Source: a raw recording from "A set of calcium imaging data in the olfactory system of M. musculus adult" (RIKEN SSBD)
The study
In vivo two-photon GCaMP imaging of the adult mouse olfactory system, from sensory neurons to mitral/tufted (M/T) cells, comparing activity during nasal airflow and during odors at several dilutions.

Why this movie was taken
It is one trial of a concentration series that includes guaiacol and acetophenone mixtures (1:100 and weaker) and a no-odor blank. The label 'Guamix8100' is read as a mixture containing guaiacol at 1:8100; its proportions are unknown. The mouse is tracheotomized, with artificial sniffing, one cycle per 0.6 s (inferred). GCaMP3 (brighter when calcium rises) is in M/T cells, probably their dendrites in glomeruli (inferred). Both panels show the same 509 x 24 µm strip. Top, gray: fluorescence. Bottom: dF/F against the mean of 48-53 s, blurred 4 µm: black no change, red +30%, yellow +80%, white +150% or more, blue -25%, cyan -50%. There are 207 frames, 0.106 s apart, each the mean of 3 scans, covering 48.0-69.8 s of a 73 s recording. Stimulus times are not recorded; odor onset near 55 s is inferred from sampled trials of the series, and offset is unknown. Motion and bleaching are not corrected and detector offset is not subtracted, so movement or focus shift can also change dF/F.

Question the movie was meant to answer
Does M/T cell calcium signal change around the time of this dilute odor, and if so where along the strip, when and in which direction?

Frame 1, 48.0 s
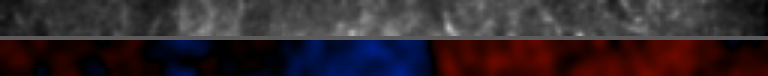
Mitral and tufted cells are the olfactory bulb's output neurons. In the bulb, each glomerulus gathers axons from sensory neurons sharing one odorant receptor, and these axons release glutamate onto the apical dendritic tufts of its M/T cells. Periglomerular and short-axon cells add inhibition, so an odor can raise calcium in one glomerulus and lower it in another. Sensory neurons can also respond to airflow itself, so artificial sniffing probably drives some activity without odor. The trial asks whether a guaiacol-containing mixture at about 1:8100 moves M/T calcium beyond that ongoing activity.

The network is now in its pre-odor state, some 7 s before the inferred onset, and it is not uniform. GCaMP3 fluorescence is patchy and fibrous, as expected of dendritic neuropil. A mid-strip territory roughly 95 µm long, about the size of a glomerulus, sits modestly below its own 48–53 s mean, while the tissue beyond its sharp border sits modestly above. These are baseline fluctuations, not odor responses. Opposite signs across one border suggest separate glomeruli at different levels of activity or different sniff phases, although local movement could contribute. A single frame cannot show a rhythm, so this spread is the yardstick for later changes.

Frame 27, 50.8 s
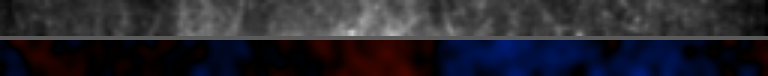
The M/T network is still in its pre-odor state, but its ongoing activity is a regular rhythm. The mid-strip territory swings between about −7% and +10% and peaks near 48.7, 49.4, 50.0 and 50.6 s, one cycle per 0.6 s. The territory beyond the sharp border beats at the same rate about half a cycle away, peaking near 48.6, 49.2, 49.7 and 50.3 s, with the outer tissue nearly in step with it. The opposite signs in the first frame were therefore two phases of one cycle, not steadily different activity levels.

A smaller neighboring territory of brighter neuropil rises and falls almost together with the mid-strip one, so both probably prefer a similar sniff phase. The far-end tissue beyond it hardly beats, staying within about ±3%.

The match to the artificial sniff cycle points to airflow-driven sensory input, with local inhibition shaping when each glomerulus peaks. The fibers hold their places through the cycle, so sideways movement is not the cause, although a rhythmic focus shift is harder to exclude. A dilute-odor response must outlast or exceed these swings of about ±10%.

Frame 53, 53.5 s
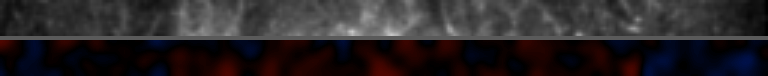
The M/T network is still in its pre-odor state, and its glomerulus-sized territories keep beating with the sniff without a lasting shift. The mid-strip territory peaks near 51.3, 51.8, 52.4 and 53.0 s and dips to about −5 to −8% between, once per 0.6 s. Across the sharp border, the neighboring territory peaks at about +5 to +9% close to each mid-strip dip, for example at 52.1 and 52.8 s, along roughly 115 µm. At 53.5 s most of the strip lies close to baseline, a moment of transition between these opposed phases.

The smaller bright territory follows the mid-strip one closely, so the two probably receive input at a similar time in each sniff, while outer tissue follows the territory across the border. Airflow-driven input is therefore the likeliest source of the rhythm, with each glomerulus keeping its own phase. Fibers beyond the border brighten in place at 52.1 s, as calcium entry would produce, though a focus shift could too. The swings have not grown since the start, so about ±10% remains the yardstick for an odor response.

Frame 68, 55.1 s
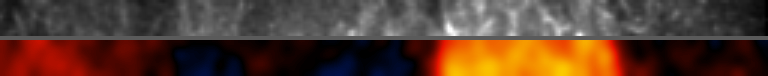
M/T dendrites in the territory beyond the sharp border have just been strongly driven, the first change to clearly exceed the ongoing swings. Along about 115 µm, GCaMP3 goes from slightly below its mean at 54.8–54.9 s to about +20% at 55.0 s and +60% at 55.1 s, roughly six times its earlier peaks. Its fibers brighten in place and both edges are sharp, favoring calcium entry within one glomerulus over a focus shift. The likely cause is odor-activated sensory axons releasing glutamate, since this matches the inferred onset.

The far-end tissue beyond the smaller bright territory rises more weakly, to about +17%. That is small beside the first surge, but this tissue hardly fluctuated before, so it has probably begun to respond too. The smaller bright territory and the mid-strip one stay near baseline, within their usual range, so no inhibition is shown.

Just before, the responding territory kept its sniff rhythm, peaking modestly at 53.9 and 54.6 s. The surge arrives when the next peak was due, probably on a fresh inhalation carrying odor. Its persistence is still untested.

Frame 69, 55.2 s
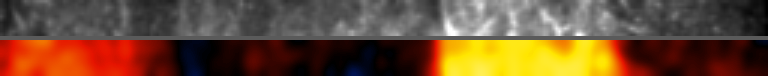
A second group of M/T dendrites has now clearly joined the response. The far-end tissue climbs from about +17% to almost +40%, and its inner part strengthens within 0.1 s, so roughly 90 µm is now active, up to the edge of the imaged strip. Because this tissue stayed within about ±3% before the odor, the rise is far outside its own range and suggests another glomerulus receiving odor-driven glutamate. Its lower signal at the same moment could mean later sensory input, receptors less sensitive to this mixture or stronger local inhibition. The brightening of its inner part could be a spread of activity or simply a weaker, later rise there.

The first territory climbs from about +60% to +83%, a smaller step than the one before, so its rise has slowed but not stopped.

The smaller bright territory and the mid-strip one between them remain near baseline. This gap argues against a strip-wide focus shift and favors selective excitation, with no clear inhibition yet.

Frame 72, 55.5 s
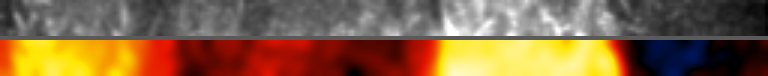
Both responding M/T groups are still gaining calcium, and the weaker one is now climbing faster. The far-end tissue rises steadily from about +40% to +77%, while the first territory goes from about +83% to +108%. Continued glutamate release from odor-activated axons probably drives both, with GCaMP3's slow kinetics smoothing the rise. The different slopes fit weaker or later input to the far-end group.

The far-end group's inner part also strengthens, but its border with the smaller bright territory stays fixed. That favors a weaker rise in place over spreading activity.

Between the responders, the mid-strip territory stays at baseline until 55.4 s, then reaches about +15% at 55.5 s, just past its earlier peaks. The smaller bright territory does much the same, reaching about +11% at 55.4 s and +14% at 55.5 s. This may be the start of recruitment in both, but one further sniff peak could look similar. Tissue past the first territory's outer edge stays within about 2–4% of baseline, so no inhibition is shown there. The surge has lasted about 0.5 s, not yet one full sniff cycle.

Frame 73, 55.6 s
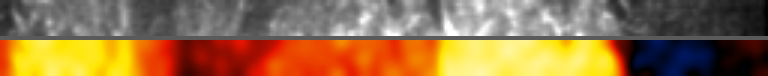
A third group of M/T dendrites, the mid-strip territory, has now joined, about 0.5 s after the first surge. GCaMP3 there jumps within 0.1 s from about +16% to +44%, along most of the roughly 110 µm up to the sharp border. Its fibers brighten in place, so the small rise at 55.5 s was probably the start of recruitment, not just an ongoing swing.

Before the odor, this territory peaked about half a sniff cycle away from the first one, so the delay may reflect its later preferred sniff phase, with odor adding to that drive. Weaker receptor sensitivity or early local inhibition could also delay it, and whether the rise lasts is untested.

The smaller bright territory, which beat together with the mid-strip one earlier, does not jump with it. It is creeping up, from baseline at 55.3 s to about +18%, beyond its earlier peaks. The two therefore respond to odor with different slopes, which favors glomerulus-specific input over a focus shift.

The first territory has leveled near +105%, and the far-end group gains to about +87%. Outer tissue is only a few percent below baseline, so inhibition is not shown.

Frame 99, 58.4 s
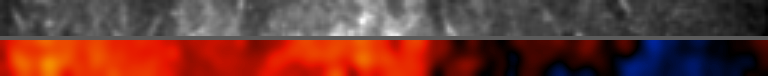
The M/T response has become glomerulus-specific in time as well as place, and each excited group now pulses with the sniff. The first territory decays fastest, but in steps: GCaMP3 rebounds near 56.2, 56.8, 57.4 and 58.1 s, to about +85, +57, +39 and +24%, and is near +6% at 58.4 s. Glutamate therefore probably still arrives with each inhalation but has less effect each time. Sensory adaptation or recruited GABAergic inhibition, including presynaptic inhibition of axon terminals, could cause this. In other mouse bulbs, glutamate input itself can adapt or facilitate over successive inhalations [PMC8059884].

The mid-strip territory dips to +36% at 56.0 s, peaks near +77% at 56.4 s and keeps pulsing every 0.6 s between about +35% and +60–75%, so its recruitment outlasts one sniff. The far-end group peaks near +91% at 55.7 s and pulses down to about +42%. The smaller bright territory reaches about +46% at 55.9 s, then falls to about +23%, its later pulses lagging the mid-strip ones slightly.

Outer tissue is at most modestly low, to about −9%, within its earlier swings, so inhibition there is unproven. Because the groups fade at different rates, waning odor alone does not explain the first territory's early decline.

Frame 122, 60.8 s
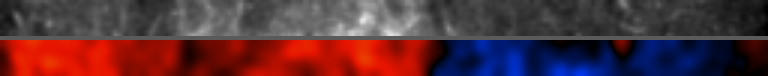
The M/T network has settled into a rhythmic, slowly weakening response, while the first responder sinks below its pre-odor mean. Mid-strip GCaMP3 peaks near +53–58% at 58.7, 59.3, 60.0 and 60.5 s and falls to about +25–28% between. One pulse per 0.6 s cycle suggests that odor-driven glutamate arrives with each inhalation. The far-end group follows with smaller swings, its peaks easing from about +53% to +45%. The smaller bright territory eases to about +12%.

The first territory still pulses weakly, but its peaks step down from about +14% at 58.6 s to baseline at 60.5 s, and it reaches about −10% at 60.8 s. Sensory adaptation removing airflow-driven input, GABAergic inhibition or post-excitatory hyperpolarization could cause this. It had similar dips before odor, so suppression remains unproven.

Its dips now coincide with mid-strip troughs. The first territory has kept nearly its pre-odor timing, whereas the mid-strip rhythm has moved by about half a cycle. Mid-strip cells are therefore probably following odor-evoked input that arrives at a different time from the airflow-evoked input that paced them before. This weakens the idea that a fixed sniff-phase preference explains their late recruitment.

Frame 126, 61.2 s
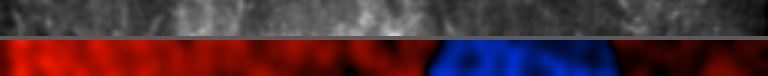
The M/T response fades in the mid-strip territory, and the expected next pulse largely fails. Mid-strip GCaMP3 reaches only about +25% at 61.0 s, where earlier pulses reached more than +50%, then falls to about +12% by 61.2 s. Less odor-driven glutamate per sniff, because the odor is waning or the receptors have adapted, could explain this. The far-end group also eases from about +32% to +25%. The smaller bright territory edges up from about +6% to +17%, so its timing again differs from mid-strip's.

The first territory holds near −11% without a visible pulse, as if its sniff-driven input has faded. Outer tissue meanwhile rises from about −6% to +6% by 61.2 s, an ordinary sniff peak, so airflow is probably still driving it. The border between them matches the outer edge of the original surge, so the low signal fills the same glomerulus-sized region. That weakens uniform bleaching or focus drift as the cause and favors local inhibition, reduced sensory drive or post-excitatory hyperpolarization. The dip must persist across more sniffs to count as suppression.

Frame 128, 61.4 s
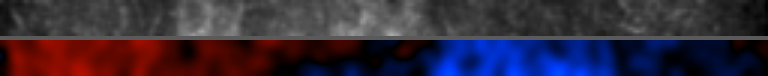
Odor-driven M/T calcium keeps falling in all the groups that were still excited, which suggests that their glutamate input is ending together. Within 0.2 s, mid-strip GCaMP3 drops from about +12% to baseline, slightly negative in places toward the sharp border. The far-end group eases to about +16% and the smaller bright territory to about +8%, so both keep some residual excitation.

This continues the decline that began around 61.0 s, with no mid-strip recovery between. It therefore looks less like a sniff trough than like calcium clearing after drive is lost, at a pace GCaMP3's slow decay could set. Odor offset would explain why several glomeruli fall at once, but the offset time is not recorded, and adaptation could contribute.

The first territory deepens slightly to about −16%, still without a sniff pulse. Outer tissue slips from about +6% to −4%, which is its usual swing after a sniff peak. The low is therefore deepest in the first responder, but later sniffs must show whether it is suppression.

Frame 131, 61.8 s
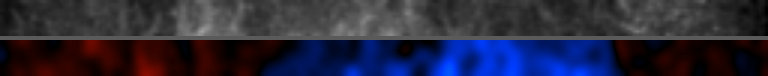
The odor-driven excitation of the M/T network is running out, while the first responder stays low through another expected sniff peak. The far-end group loses GCaMP3 signal steadily, from about +15% to +5–7%, and the smaller bright territory falls to near baseline. Mid-strip calcium does not rebound and sits at about −8%, within pre-odor swings. Loss of odor-evoked glutamate, through odor clearing or receptor adaptation, with GCaMP3's slow decay, could explain the shared decline.

The first territory holds near −17%, deeper than any pre-odor swing, and has now been below about −10% for about 1 s, more than one cycle. Its calcium is almost flat where a pulse was due. Outer tissue instead recovers to slightly above baseline by 61.8 s, again stopping at the first territory's border. These opposite directions weaken a shared focus shift and favor glomerulus-specific suppression, by local inhibition or reduced sensory drive, though more sniffs are needed to establish it.

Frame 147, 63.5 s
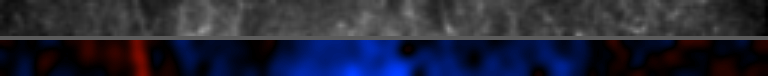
The first responder's M/T dendrites stayed suppressed across several sniffs and have only now partly rebounded. GCaMP3 there holds near −17 to −19% through 62.7 s, almost without a sniff pulse, then rises to about −6% at 63.5 s as its fibers brighten in place. With the earlier low signal, this makes over 2 s of depression, about twice as deep as the pre-odor dips. Rapid recovery argues against bleaching.

The mid-strip territory settles near −10 to −12% and has also lost its rhythm, where it used to swing by about ±7%. Outer tissue and the smaller bright territory keep beating every 0.6 s near their pre-odor size, so airflow has not stopped. The two most sustained lows therefore lie where the airflow-driven pulses have vanished. This favors reduced sensory drive, through receptor adaptation or presynaptic inhibition, over a simple dimming. Elsewhere, M/T suppression is nearly always accompanied by reduced glutamate input [PMC8059884], although hyperpolarized dendrites could also stop responding.

The far-end group is mostly back at baseline, except for a thin oblique process that still holds about +13–20%, perhaps one dendrite or axon clearing calcium slowly.

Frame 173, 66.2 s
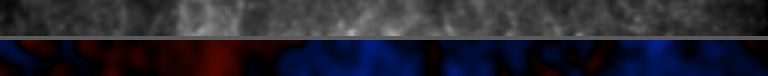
The first responder's M/T dendrites have recovered both their level and their sniff rhythm, while the mid-strip territory stays depressed. In the first territory, GCaMP3 dips to about −12% at 63.9 s, then peaks at about +6 to +10% near 64.1, 64.7, 65.4 and 65.9 s, with shallow dips between, and is slightly below baseline at 66.2 s. Its fibers brighten in place within the old borders, and the swings are nearly as large as before odor. This is probably a return of airflow-driven input, not a new odor response, and the preserved fiber pattern argues against lasting focus drift as the cause of the earlier low.

The mid-strip territory stays about 6–12% low. A faint pulse of about ±2% has returned there, again opposed to the first territory and close to its pre-odor phase, so recovery may be starting. Depression following excitation, slower to lift in the later-recruited glomerulus, could reflect adapted sensory input, local inhibition or hyperpolarization. Uniform bleaching does not fit.

The smaller bright territory keeps its ordinary swings of about ±5–7%, and the oblique process fades.

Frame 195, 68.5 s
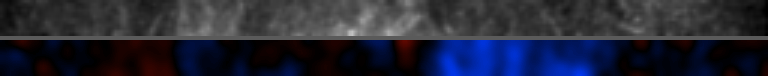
The first responder's M/T dendrites sink again beneath their sniff rhythm, while the mid-strip ones slowly regain theirs. In the first territory, each GCaMP3 peak is lower than the last, from about +7% at 66.5 s to baseline at 67.1 s and −8% at 68.2 s, and the level reaches about −14% by 68.5 s. Its pulses also shrink, to about half their pre-odor size, and its fibers dim in place up to the sharp border. The mid-strip territory remains mostly 4–12% low, but its pulses strengthen and their peaks climb, touching baseline at 68.5 s.

The renewed low is not yet as deep as the first one. Its shrinking pulses suggest reduced airflow-driven input once more, although slow inhibition or an ongoing slow fluctuation could also lower the level. Because it begins several seconds after the odor-driven excitation faded, calling it a lasting odor aftereffect is insecure.

Outer tissue peaks near 66.5, 67.1, 67.7 and 68.4 s and the smaller bright territory near 66.2, 66.8, 67.4 and 67.9 s. Each beats once per sniff, and the offset suggests their different sniff timing persists after the excitation.

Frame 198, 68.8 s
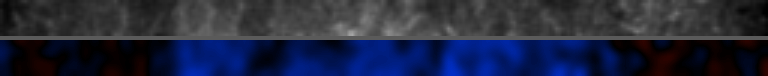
M/T calcium falls in the mid-strip and smaller bright territories as they enter the low phase of their shared sniff rhythm, while the first responder hardly moves. Mid-strip GCaMP3 slides from near baseline to about −10% by 68.8 s, and the smaller bright territory falls slightly ahead of it to about −12%. The two move together, as they did before odor, and this low is a little deeper than either reached then.

The first responder rises only from about −14% to −11%, a much smaller swing than before odor, so its airflow-driven pulse is still weak. Outer tissue dips by about 5% at 68.6–68.7 s and is back near baseline by 68.8 s, while the far-end group stays at baseline.

This staggered timing fits airflow-driven input reaching glomeruli at different sniff phases, on mid-strip and first-responder baselines still lowered by adaptation or inhibition. Fibers stay in place and the far-end group is unchanged, which argues against uniform bleaching, though a local focus shift could contribute.

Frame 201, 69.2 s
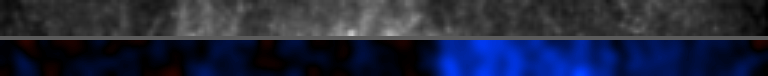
The M/T network completes a sniff cycle, with activity trading across the sharp border around a lowered level. Mid-strip GCaMP3 climbs from about −11% at 68.9 s to near baseline by 69.2 s as its fibers brighten in place, and the smaller bright territory rises from about −12% to −4%. The first responder sinks from about −11% to −17%, as deep as its earlier low.

The same arrangement appeared at 68.5 s, roughly one sniff earlier, so this is the half-cycle opposition seen before odor. Outer tissue peaks at only about +3% near 69.0 s, one sniff after its 68.4 s high, then falls to about −6%.

Airflow-driven glutamate arriving at different sniff phases, shaped by local inhibition, fits best. The opposite directions argue against bleaching, though local focus shifts remain possible. The first responder moves by only about 6%, less than half its pre-odor swing, around a level well below its mean. That suggests reduced drive or inhibition beneath this rhythm.

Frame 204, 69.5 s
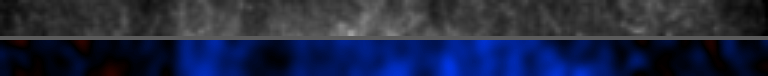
The M/T network turns through the next half of its staggered rhythm, and the central territories meet at a shared low. Mid-strip GCaMP3 falls from near baseline to about −10% by 69.5 s, and the smaller bright territory falls with it to about −12%, slightly ahead. The first responder eases from about −17% to −11% at 69.3–69.4 s, then slips to −13%. Outer tissue recovers from about −8% to near baseline.

Much the same arrangement and order appeared at 68.8 s, about one sniff earlier. This supports airflow-driven glutamate reaching glomeruli at different phases of each sniff.

The far-end group stays near baseline, its edge with the smaller bright territory sharp, so the low is not strip-wide. That argues against uniform bleaching. The shared low is largely a matter of phase in the mid-strip and smaller bright territories, which touched or approached baseline half a cycle before. In the first responder it sits on a lowered level, as reduced drive or local inhibition would produce, though local focus drift remains possible.

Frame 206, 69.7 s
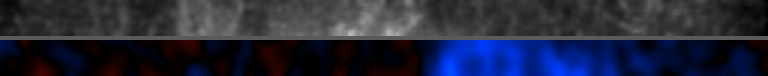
The M/T network again trades activity across the sharp border, one more turn of its sniff rhythm. Mid-strip and smaller bright GCaMP3 climb from about −10 to −12% to baseline within 0.2 s, their fibers brightening in place, while the first responder sinks from about −13% to −17%. The same arrangement appeared at 68.5 and 69.2 s, fitting airflow-driven glutamate that reaches these glomeruli at different phases of a 0.6 s sniff. Outer tissue slips to about −4%; the far-end group stays near baseline.

Mid-strip cells have regained most of their pre-odor swing, so their share of the low at 69.5 s was mainly sniff phase. Only the first responder stays low in both phases, and its pulse is still about a third of its pre-odor size.

The trial thus shows glomerulus-specific excitation from about 55 s, strongest and earliest-ending in the first responder, which later has recurring lows with weak pulses. Reduced input or inhibition fits these best, but slow fluctuation or local focus drift is not excluded.

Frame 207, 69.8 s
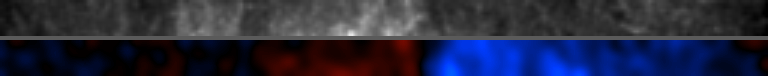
The mid-strip M/T dendrites carry their sniff-timed rise above their pre-odor mean, while the first responder across the sharp border stays suppressed. Mid-strip GCaMP3 goes from baseline to about +5% within 0.1 s, up to +10% in places, along roughly 100 µm ending at that border. This stays within the pre-odor swings, so it is probably airflow-driven glutamate input rather than a new odor response. Its sniff peaks have been climbing toward baseline for the last few seconds, so the mid-strip depression is probably lifting.

The first responder holds near −18%, as low as in its first depression, and outer tissue slips to about −8%, as it did one sniff earlier. The smaller bright territory stays near baseline, its rise ending slightly before mid-strip's.

Opposite signs across one border match the pre-odor pattern, suggesting that ongoing alternation outlasts the odor excitation. The first responder's low remains at the movie's end, with inhibition, reduced input and local focus drift still unresolved.

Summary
Odorant-tuned sensory axons excite mitral/tufted (M/T) dendrites within glomeruli, while airflow probably adds rhythmic drive and local interneurons add inhibition. From 48.0 to 54.9 s, neighboring glomerulus-sized territories beat once per 0.6 s sniff, about half a cycle apart across one sharp border, within about ±10%; the far-end group hardly beat. At 55.0–55.1 s the territory beyond that border surged to about +60%, reaching +108% at 55.5 s. The far-end group joined at 55.1 s and reached about +91% at 55.7 s. The smaller bright territory crept up from about 55.4 s to +46%, and the mid-strip territory jumped at 55.6 s, peaking near +77% at 56.4 s. All then pulsed with the sniff. The first responder decayed stepwise to near baseline by 58.4 s, while mid-strip calcium kept pulsing to above +50% until 60.5 s. All remaining excitation fell together from about 61 s and had largely gone by 61.8 s. The first responder lay near −17 to −19% until 62.7 s, almost without sniff pulses, beat around baseline from 64 to about 67 s, then sank again to −18% by the end. Mid-strip calcium stayed about 10% low from about 62 s, first without a rhythm, and recovered it gradually, reaching baseline at its sniff peaks from 68.5 s.

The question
Largely answered. M/T calcium clearly rises near the inferred onset: from 55.0–55.1 s in the first responder and far-end group and 55.4–55.6 s in the smaller bright and mid-strip territories, up to ten times the pre-odor swings. Outer tissue shows no clear excitation. In the no-odor trial of the series, the same strip keeps its sniff rhythm throughout, with only one slightly larger pulse at 55.3 s and a far-end rise of up to about 20%, so most of the response depends on odor; part of the far-end signal may reflect valve switching or residual odor. The same groups respond in the same order, and mostly more strongly, at 1:900 and 1:100. Decreases come later, most strongly in the first responder (61.4–62.7 and 68.5–69.8 s). They have no counterpart in the no-odor trial, and lows follow the response in the other odor trials too, so the first lows are probably an odor aftereffect. The first responder's late course differs between trials, so its second low is less secure. Fibers shift by less than 1 µm, so sideways movement is an unlikely cause, but local focus change is not fully excluded. Odor offset is not recorded; the joint fall near 61 s suggests it. Attribution to guaiacol itself is not settled, because the odor is a mixture.

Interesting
1. The first responder is strongest and earliest to end, while the mid-strip territory starts about 0.5 s later and lasts longer. High-affinity receptors that adapt quickly, or early recruited inhibition, could explain this. The order repeats in the stronger guaiacol trials, but its cause is uncertain. Imaging glutamate release over the same glomeruli would test it.

2. After the odor, the first responder and mid-strip territories are not only low but have lost their sniff pulses, while outer tissue and the smaller bright territory keep theirs. Reduced airflow-driven input, through adapted receptors or presynaptic inhibition, would produce both; elsewhere, M/T suppression is nearly always accompanied by reduced glutamate signals [PMC8059884]. Hyperpolarized dendrites that fail to respond could look similar. Confidence is high that the lows are territory-specific and moderate that input is reduced. Glutamate or axon-terminal imaging and local GABA-receptor block would separate these.

3. Opposition across the sharp border gives way to shared pulses during the odor because the mid-strip rhythm moves by about half a cycle, while the first responder keeps nearly its old timing. The mid-strip rhythm returns close to its old phase afterward. The same shift appears in all the odor trials examined and not in the no-odor one, so confidence is fairly high that odor resets its phase. Odor-evoked input arriving at a different time from airflow-evoked input could explain it. Recording airflow and varying the sniff rate would test this.

